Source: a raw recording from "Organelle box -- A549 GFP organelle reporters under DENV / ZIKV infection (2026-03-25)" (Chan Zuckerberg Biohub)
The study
Live A549 human lung adenocarcinoma cells, each well carrying one GFP-tagged organelle marker, are imaged in 3D every 6 hours on a spinning-disk confocal in two uninfected wells, one Dengue-virus well and one Zika-virus well. With this marker there are 18 uninfected, 9 Dengue and 9 Zika fields. Fields of one well may overlap and are not independent replicates.

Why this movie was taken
It is one uninfected control field (well A1), for comparison with infected fields shown at the same layout, scale and contrast. It was not chosen for what it shows and may be uneventful. Left: GFP-tagged NPM1, a nucleolus marker, as a maximum projection that may not span the cells' whole depth; gamma 0.7, and the brightest parts can saturate. Right: label-free phase, one plane, reconstructed from brightfield. No virus was added to this well. There are only 4 frames, at 0, 6, 12 and 18 h after the first; cells can move, divide or detach unseen between them. 0.353 µm per pixel. No correction for bleaching, drift or focus was added.

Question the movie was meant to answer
In uninfected cells, what do the NPM1 signal and the cells' number, shape and position look like over 18 h, and does anything change between frames?

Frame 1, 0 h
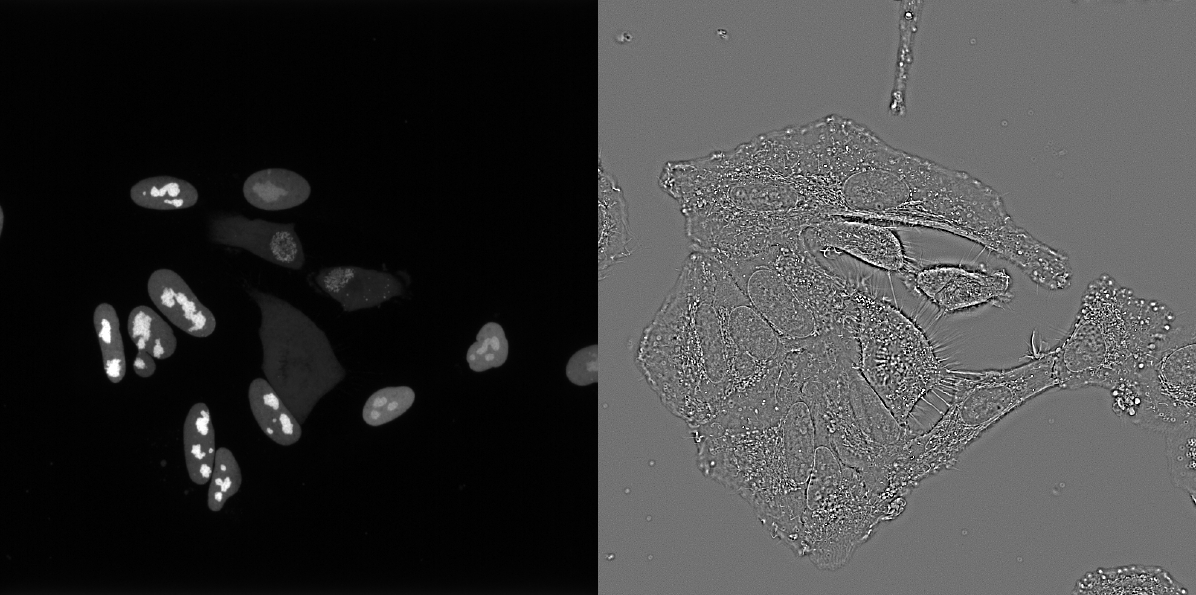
These are A549 lung carcinoma cells carrying GFP-tagged NPM1, an abundant protein of the nucleolus's granular component, where ribosomal subunits are assembled. In other work, NPM1 condenses with ribosomal RNA and proteins, exchanges with the nucleoplasm, and at mitosis disperses, part of it coating the chromosomes (PMC4032110). This uninfected well shows how much NPM1 and cell layout vary without virus, the baseline for the Dengue and Zika fields.

The cells form a spread, cohesive island with open substrate around it. Ten whole nuclei are in interphase, most holding several irregular, NPM1-rich nucleoli over a dimmer nucleoplasmic pool, as expected of cells making ribosomes. One nucleus carries a bud with its own nucleolus. Three show NPM1 only about twofold enriched in nucleoli, against four- to fivefold in the rest: one at the top of the island, and two to its right whose nucleoplasm is also brighter.

The population is also dividing. One large cell has NPM1 spread throughout, and its chromosomes, showing as dark exclusions with no visible NPM1 coat, form two bars about 8 µm apart joined by a crossbar rather than one straight plate. This is probably a multipolar metaphase; anaphase with bridging chromosomes or unfinished alignment is possible. Next to it, two smaller cells are probably newly separated daughters: NPM1 is gathering in many fine foci in each nucleus, resembling prenucleolar bodies, while some remains cytoplasmic. Retraction fibres anchor all three cells, consistent with mitotic rounding.

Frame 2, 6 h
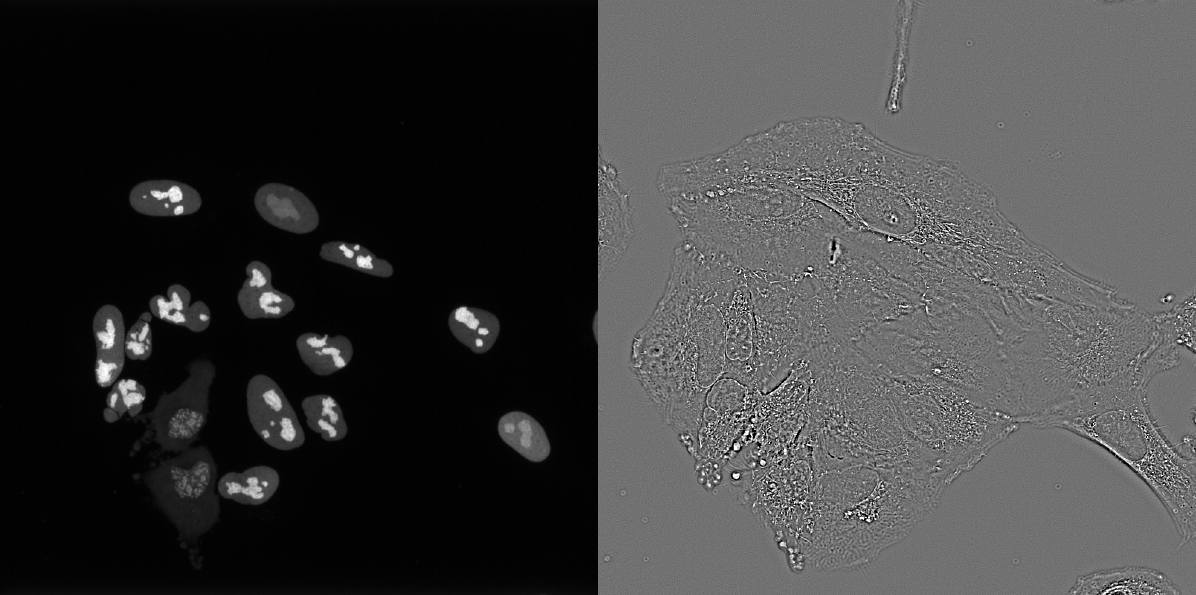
The population has kept dividing and rebuilding nucleoli: whole nuclei rise from about a dozen plus the mitotic cell to about 16. The three rounded cells are gone, and flattened cells with large, compact, NPM1-rich nucleoli fill their region. This supports the earlier reading of mitosis and early G1, although 6 h gaps hide individual lineages. The retraction fibres have gone, and the cells have spread to close the gap in the island.

A new pair at the lower left, probably sister cells, now shows the same stage: NPM1 is dim in the cytoplasm and gathered in many nuclear foci, some coarser than in the first pair, perhaps because they are fusing. Blebs at their margins fit respreading. They probably come from the elongated nucleus that lay there. The large left-hand oval and the budded nucleus have also given way to smaller lobed ones, so their cells probably divided unseen. Four two-way divisions, less one low-enrichment nucleus gone from the right, account for 16, so the branched mitosis need not have made extra nuclei.

Several newcomers are lobed or carry small satellites, probably from uneven nuclear reassembly or missegregation. Other neighbours largely keep their nucleolar layout. The low-enrichment upper nucleus is unchanged, which rules out only a state shorter than 6 h.

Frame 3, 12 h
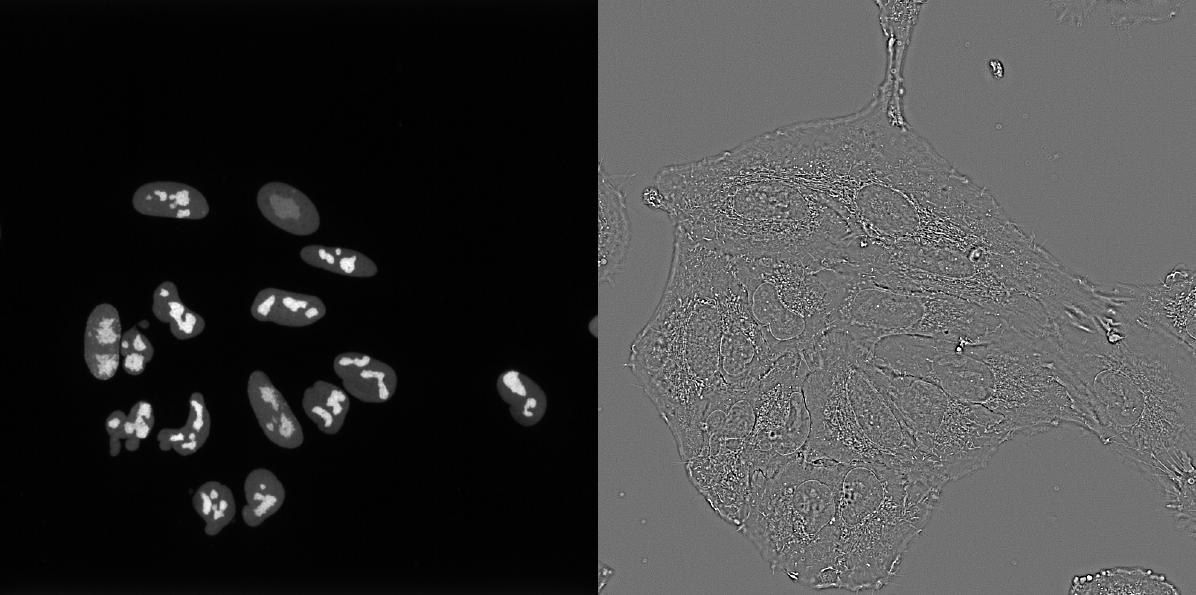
The second newly divided pair has probably completed nucleolar rebuilding. No cell now has cytoplasmic NPM1 or many fine foci, and where the pair lay, lobed nuclei hold a few compact nucleoli within spread cells whose blebbing margin has smoothed. This fits import of NPM1 and fusion of foci as rRNA synthesis resumes, although the 6 h gap blurs which nucleus is which.

Three large oval nuclei have moved the other way. Two, at the left edge and lower centre of the island, have granular, frayed nucleoli about 23% and 15% dimmer than at 6 h, with specks around them and a brighter nucleoplasm. The upper-left one changes more mildly: its nucleoli are about 20% dimmer, more ragged and more divided. Other nuclei that can be followed stay level or brighten, so this is not bleaching. Late G2 or early prophase, as NPM1 starts to leave, is the likeliest reading; nucleolar stress is possible.

One lobed central nucleus has become a smooth oval, so some lobing is temporary, while others stay budded. The low-enrichment upper nucleus is again unchanged. Whole nuclei number about 15; the remaining low-enrichment right-hand one is missing, probably having migrated out of view. The island has joined a process from above and broadened its right-hand bridge.

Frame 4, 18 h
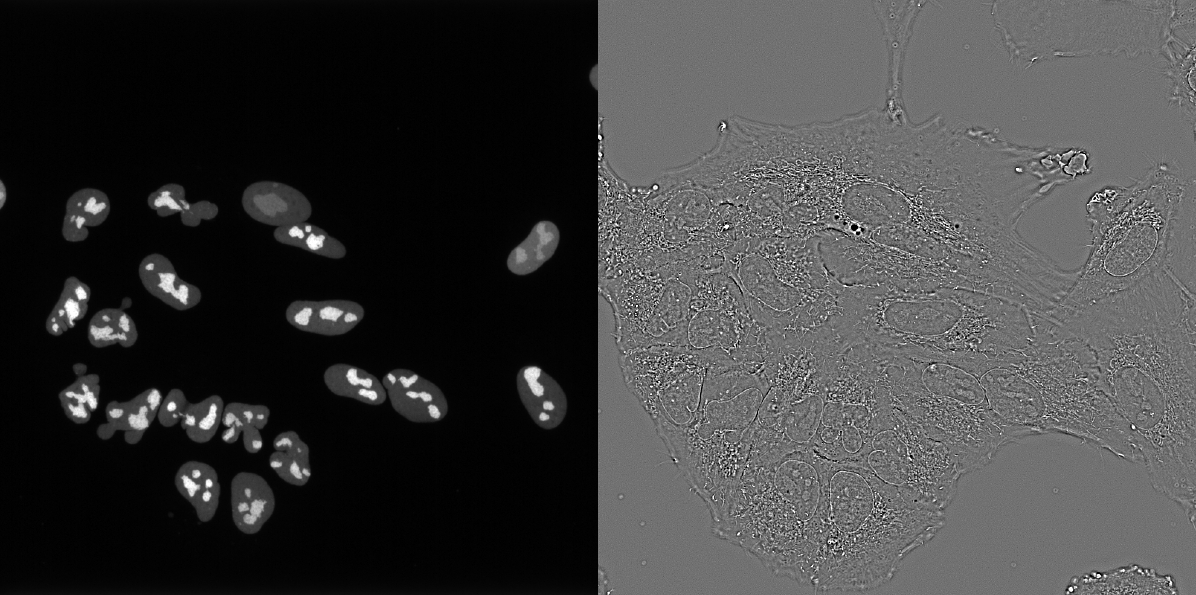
The two frayed, dimmed nuclei seen at 12 h have probably divided, which favours late G2 or early prophase over nucleolar stress. Both are gone, and smaller, lobed nuclei with compact, NPM1-rich nucleoli lie around their former positions. The smooth upper-left nucleus, whose nucleoli had dimmed more mildly, has also given way to two lobed ones, so its cell has probably divided too: all three nuclei that lost nucleolar NPM1 by 12 h have been replaced. No cell is caught in mitosis: the rest of mitosis and nucleolar rebuilding apparently fit within 6 h.

Whole nuclei rise from about 15 to 19, matching three divisions plus a low-enrichment nucleus on the right, possibly the missing one returned. Lobing again follows division, probably from uneven nuclear reassembly; one of the upper-left nuclei has outer lobes with almost no nucleolar NPM1. The lower-right nucleus of the bottom pair has lost its bud and rounded. Its nucleoli are now about 13% dimmer, perhaps an approach to mitosis.

The upper nucleus persists with its low nucleolar enrichment. Low expression alone would not explain this, since its nucleoplasm is about as bright as its neighbours'. The island has met the cell at its left and joined more cells on the right. Without virus, then, proliferation itself varies NPM1 brightness, nucleolar form and nuclear shape.

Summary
NPM1 condenses with ribosomal RNA and proteins in the nucleolus's granular component, where ribosomal subunits are assembled. In other work it disperses when rRNA synthesis stops at mitosis and returns through small prenucleolar foci. These four frames fit that cycle, in different cells rather than one followed throughout.

At 0 h, one cell had NPM1 spread throughout and chromosomes excluding it in a branched figure, probably a multipolar mitosis, while two probable daughters held fine nuclear foci. By 6 h, flattened cells with compact nucleoli filled that region, another probable sister pair was at the foci stage, and two further nuclei had probably divided unseen. By 12 h, no cell had cytoplasmic NPM1, but three large nuclei had dimmer nucleoli, two of them clearly frayed. By 18 h all three were gone, with smaller lobed nuclei nearby, so they had probably divided. Whole nuclei numbered about 13 (counting the mitotic cell as one), then 16, 15 and 19, altered by division and by movement across the field's edge. The island spread and joined neighbouring cells.

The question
Partly answered. Across all frames, most uninfected nuclei hold several bright, irregular NPM1-rich nucleoli over a dimmer nucleoplasm, within spread, cohesive cells. A minority have NPM1 only about twofold enriched in nucleoli, and such nuclei occur in other uninfected fields too. NPM1 does change: it is dispersed or in many foci around division (0 and 6 h), compact in most nuclei later, and 15–23% dimmer in the nucleoli of three nuclei at 12 h that are replaced by 18 h. Nuclei become more numerous and often lobed, and the island fills its gap and widens. No wave of death or detachment is visible. Because the gaps are 6 h, lineages and mitotic timing are inferred. One field cannot set the range for uninfected wells, nor show any virus effect.

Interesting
1. Many presumed new nuclei are lobed or budded, some with small satellite bodies (6–18 h), and one mitosis at 0 h has a branched chromosome figure. Lobed nuclei are common in other uninfected fields too. Multipolar division, which in other tumour lines shares chromosomes unequally (PMC2289843), missegregation or uneven nuclear reassembly could explain them; one lobed nucleus apparently smoothed by 12 h. I am confident of the shapes, not the cause or any link between them. Image histone, lamin and spindle-pole markers every few minutes, comparing untagged cells to exclude a tag effect.

2. Three large nuclei lost nucleolar NPM1 by 12 h before probable division, while the others that could be followed stayed level or brightened. NPM1 may loosen in late G2, since catching three brief prophases together is unlikely, though possible. Moderately sure they divided, unsure of the stage. Pair NPM1 with a cell-cycle reporter and an rRNA-synthesis label, and test CDK1 inhibition.

3. The upper nucleus keeps low nucleolar enrichment for 18 h without apparent division. The right-hand nuclei have the same twofold enrichment but about twice the brightness, so expression level alone does not explain it; a tag that enters nucleoli poorly in some cells, arrest or reduced rRNA synthesis is possible. The upper nucleus's identity is fairly secure, its cause is not. Stain total NPM1, label nascent RNA, and follow it longer.

